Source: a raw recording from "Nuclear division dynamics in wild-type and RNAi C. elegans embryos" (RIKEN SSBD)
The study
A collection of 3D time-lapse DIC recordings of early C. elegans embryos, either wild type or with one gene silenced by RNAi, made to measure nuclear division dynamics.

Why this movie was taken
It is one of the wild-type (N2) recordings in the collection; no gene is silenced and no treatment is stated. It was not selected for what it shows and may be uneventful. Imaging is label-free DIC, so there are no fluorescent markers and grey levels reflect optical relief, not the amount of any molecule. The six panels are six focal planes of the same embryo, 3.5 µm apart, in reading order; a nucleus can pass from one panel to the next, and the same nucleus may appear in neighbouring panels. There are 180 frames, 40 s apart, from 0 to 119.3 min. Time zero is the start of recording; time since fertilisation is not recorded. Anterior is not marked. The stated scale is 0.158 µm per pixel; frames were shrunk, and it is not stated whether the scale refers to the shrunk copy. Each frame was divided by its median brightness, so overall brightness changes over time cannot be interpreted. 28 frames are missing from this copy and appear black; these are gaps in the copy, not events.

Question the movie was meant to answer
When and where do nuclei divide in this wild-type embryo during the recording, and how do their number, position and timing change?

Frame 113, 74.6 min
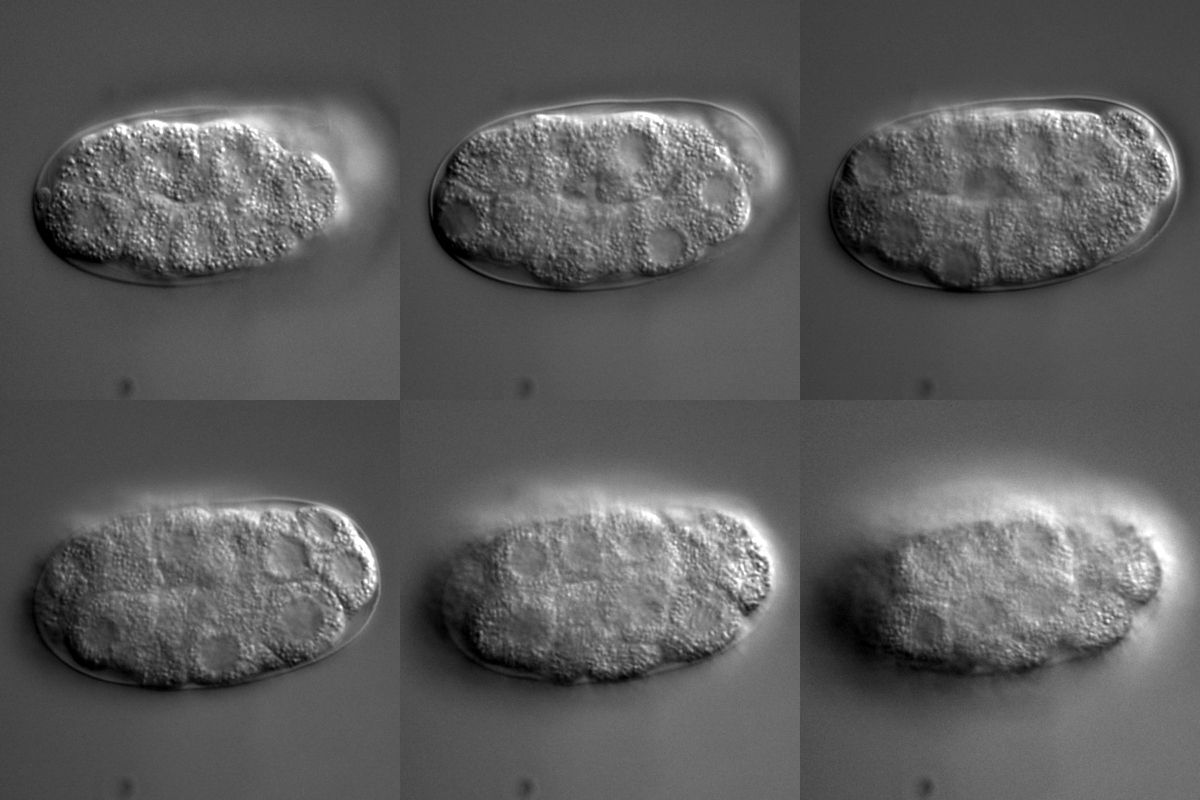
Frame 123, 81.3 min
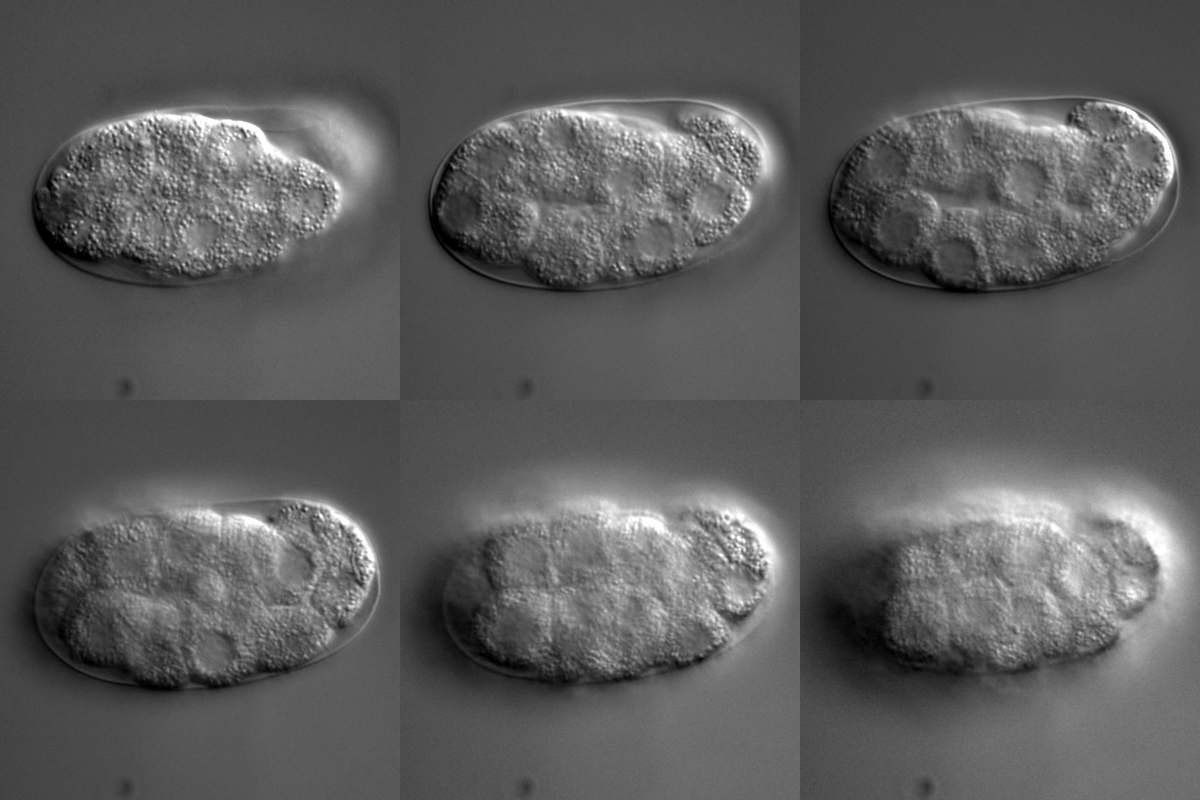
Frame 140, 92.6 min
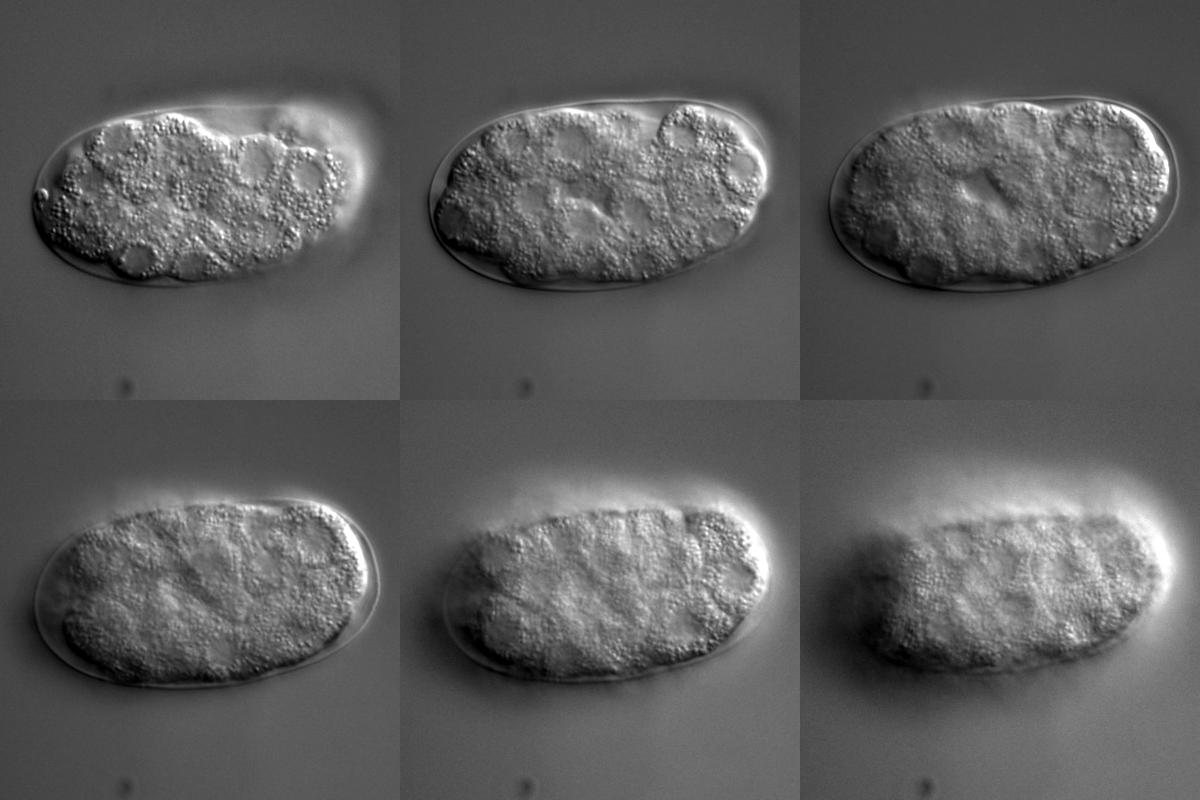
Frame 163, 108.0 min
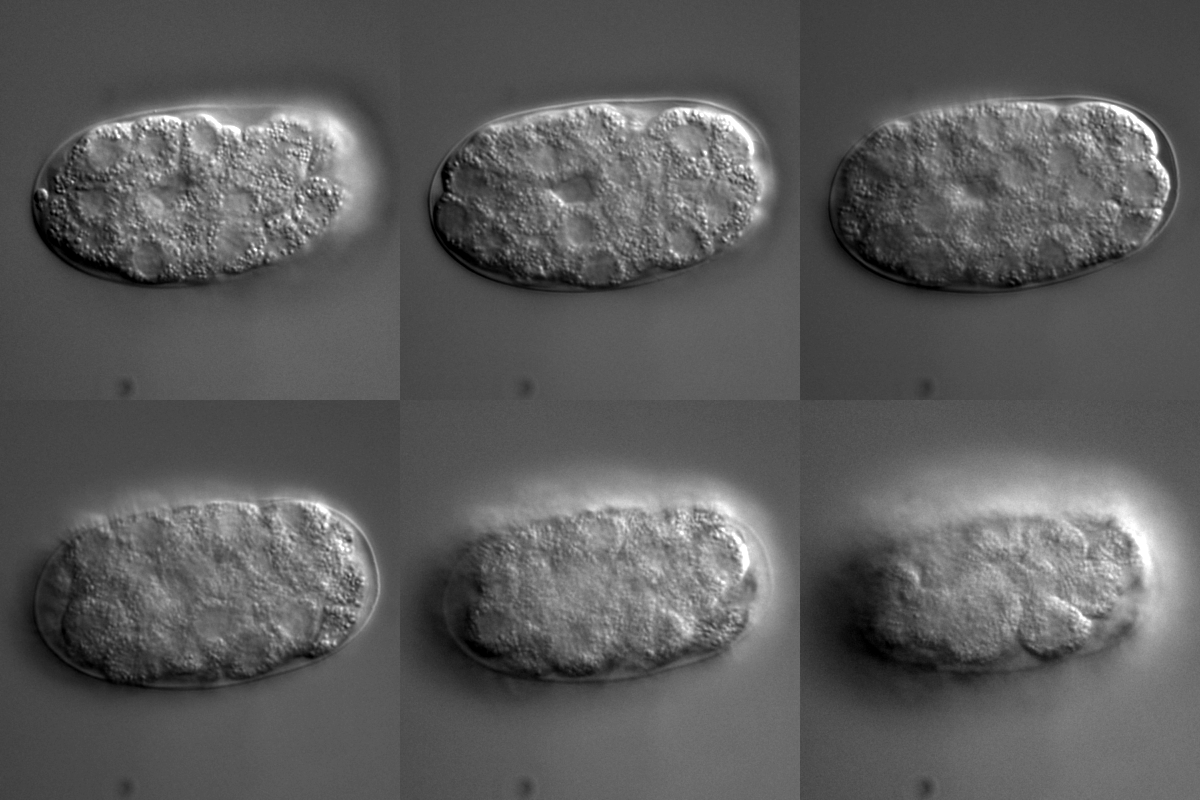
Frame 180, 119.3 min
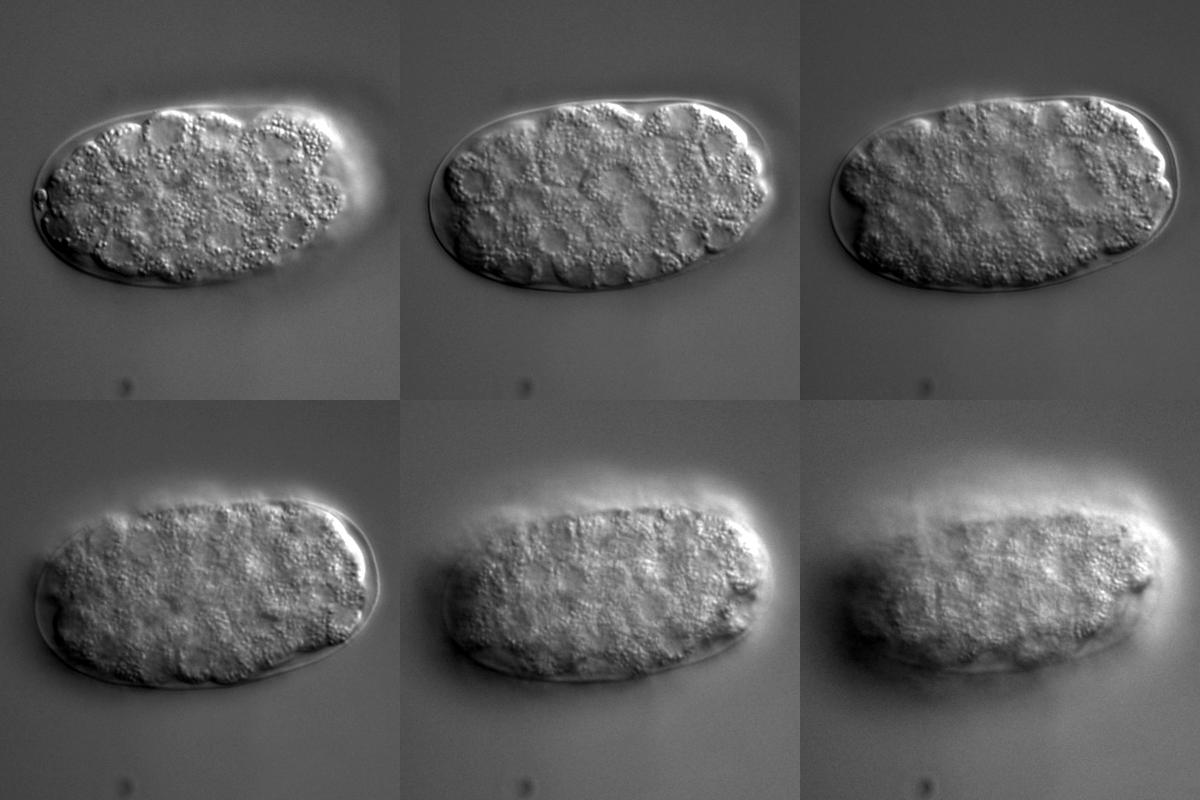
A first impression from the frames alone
The probable blastocoel changes from a long midline slit to a compact cavity anterior to the gut precursors, then closes between 108.6 and 112.0 min. Seen: a narrow space runs lengthwise between central cells at about 71-81 min. It shrinks in the AB wave. By 92.0-92.6 min it reopens as a short irregular cleft just anterior to where the probable Ea nucleus lay at 84.6-88.0 min. It stays open and sharp at 102.0-108.6 min and is gone at 112.0 min, during the next AB wave. The earlier notes record opening and closing but not this change of place and shape. Inference: ingressing E cells may occupy the posterior part of the space and leave the cavity anterior, among future pharyngeal or mesodermal cells. Mitotic rounding or MS-descendant movement may then squeeze out the remaining fluid. Loss in about 3 min after more than 15 min of apparent persistence suggests an active or pressure-driven event rather than slow drift.

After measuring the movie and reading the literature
Worm embryo's inner cavity shrinks, then closes
In one normal worm embryo a fluid-like space among the inner cells shortened, persisted as a small mid-body pocket for about 25 minutes, and vanished during a round of cell division, but in the only other normal embryo where this could be tested a similar pocket survived that round.

Against the claim first: closure by AB mitosis failed in the only other embryo where it could be tested (0 of 1), and the slit-to-pocket change was not clearly repeated in 3 other wild types. Cell identity, fluid, volume and cause are untested.

At about the 26-cell stage a C. elegans embryo is mainly one layer of cells around a small blastocoel, known to provide space for the gut precursors Ea and Ep. The first reader proposed that it changes from a slit to a compact anterior cavity and is then squeezed shut by AB mitosis.

In the main embryo the space is seen: smooth, angular, bordered by several cells, in more than one plane. Relief scores alone overlap those of nuclei and dip when the area is near its largest, so shape and texture carry the identification.

Its history needs correction. In plane 2 the slit covers about 0.44-0.77 of embryo length at 71-75 min and 0.38-0.58 by 81-83 min, while a large nucleus, probably Ea but not lineaged, moves in beside it. The later cavity spans 0.41-0.60 with its centroid at 0.48-0.51 in all 12 traced frames: a mid-embryo remnant of the slit, not a new anterior cavity.

Closure is two-phase. Traced area falls from about 36 square micrometres at 98 min to 16 at 109.3, then 5.5 at 110.7, and is untraceable at 111.3 min. Only the fast step coincides with AB division. These are single-plane traces with planes 3.5 micrometres apart, so sectioning could distort the curve; loss from planes 1-3 together makes it an unlikely cause of the disappearance.

Of three other wild types, 030304_05, staged within about two minutes, has a clear pocket from about 88-92 min. It is small before the AB wave, widens during it and remains at 119.3 min. 030218_05 shows a small brief cleft. 070111_03 runs late and shows none. So 2 of 4 wild types have a clear pocket, and 1 of 2 testable lost it in the AB wave.

The best explanation is ordinary: a blastocoel partly filled by ingressing gut cells, with the remnant consumed by inner-cell packing and division perhaps speeding the end in this embryo. Mounting could explain the variation. CShaper, the nearest paper opened, reports the blastocoel and calls systematic characterization lacking; what is left as new is a variable time course of the remnant in two embryos. The record does not mention it.

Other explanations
1. AB mitotic rounding squeezes out the fluid. FOR: in the main embryo the last 16 um2 goes in about 2 min as surface nuclei vanish. AGAINST: half of peak area is lost earlier; in 030304_05 the pocket is small at 106-110 min, widens at about 112-114 min while cells round and divide, and persists. As sole or general cause 8%; as contributor in this embryo 50%.
2. Inner-cell (MS/E descendant) division or movement closes it. FOR: early shrinkage; nuclei directly against the cavity. AGAINST: not lineaged, so unproved. 50%, overlapping the main explanation.
3. Nucleus, vacuole or DIC relief at one interface. FOR: relief score overlaps nuclei. AGAINST: angular outline, several bordering cells, several planes, more than 20 min. 5%.
4. Optical sectioning or focus: a space moving or thinning between planes 3.5 um apart could seem to shrink in plane 2. AGAINST: planes 1-3 all lose it and neighbouring nuclei stay in plane. As full cause of disappearance 8%; it could distort the area curve.
5. Mounting pressure or medium enlarged the space in some embryos. FOR: large variation; visible space under the shell in 030304_05. Not testable. 25% as contributor.

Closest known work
Nearest: PMC7721714 (CShaper; opened by passages). Same: a blastocoel forms at the centre before gastrulation at the 26-cell stage and gives space for Ea/Ep ingression; its text says Supplementary Fig. 11 shows three discrete cavities (not viewed) and that systematic characterization is lacking. Left as new: the passages read give no time course of shrinkage or closure after ingression.
PMC3583717 (opened by passages). Same: microscopic blastocoel at 26 cells; E internalization; synchronous coplanar AB divisions over the internal mass. Differs: passages read do not follow the blastocoel afterwards.
PMC5477254 (opened by keyword): no match for blastocoel or cavity.
PMC10081768 (not opened): apical constriction in C. elegans gastrulation.
Nance and Priess 2002 is cited by CShaper for blastocoel formation; not read.

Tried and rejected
DIC shear deconvolution: saturated, could not separate cavity from nuclei; discarded. Dipole kymograph: display saturated, nuclei also score, pixel counts above threshold meaningless; only maxima quoted, with their overlap. Fixed-window relief responds to passing nuclei and granules, especially in the higher-contrast 030304_05, so images decide there. No automatic volume segmentation succeeded. One search was refused because the quota was used.

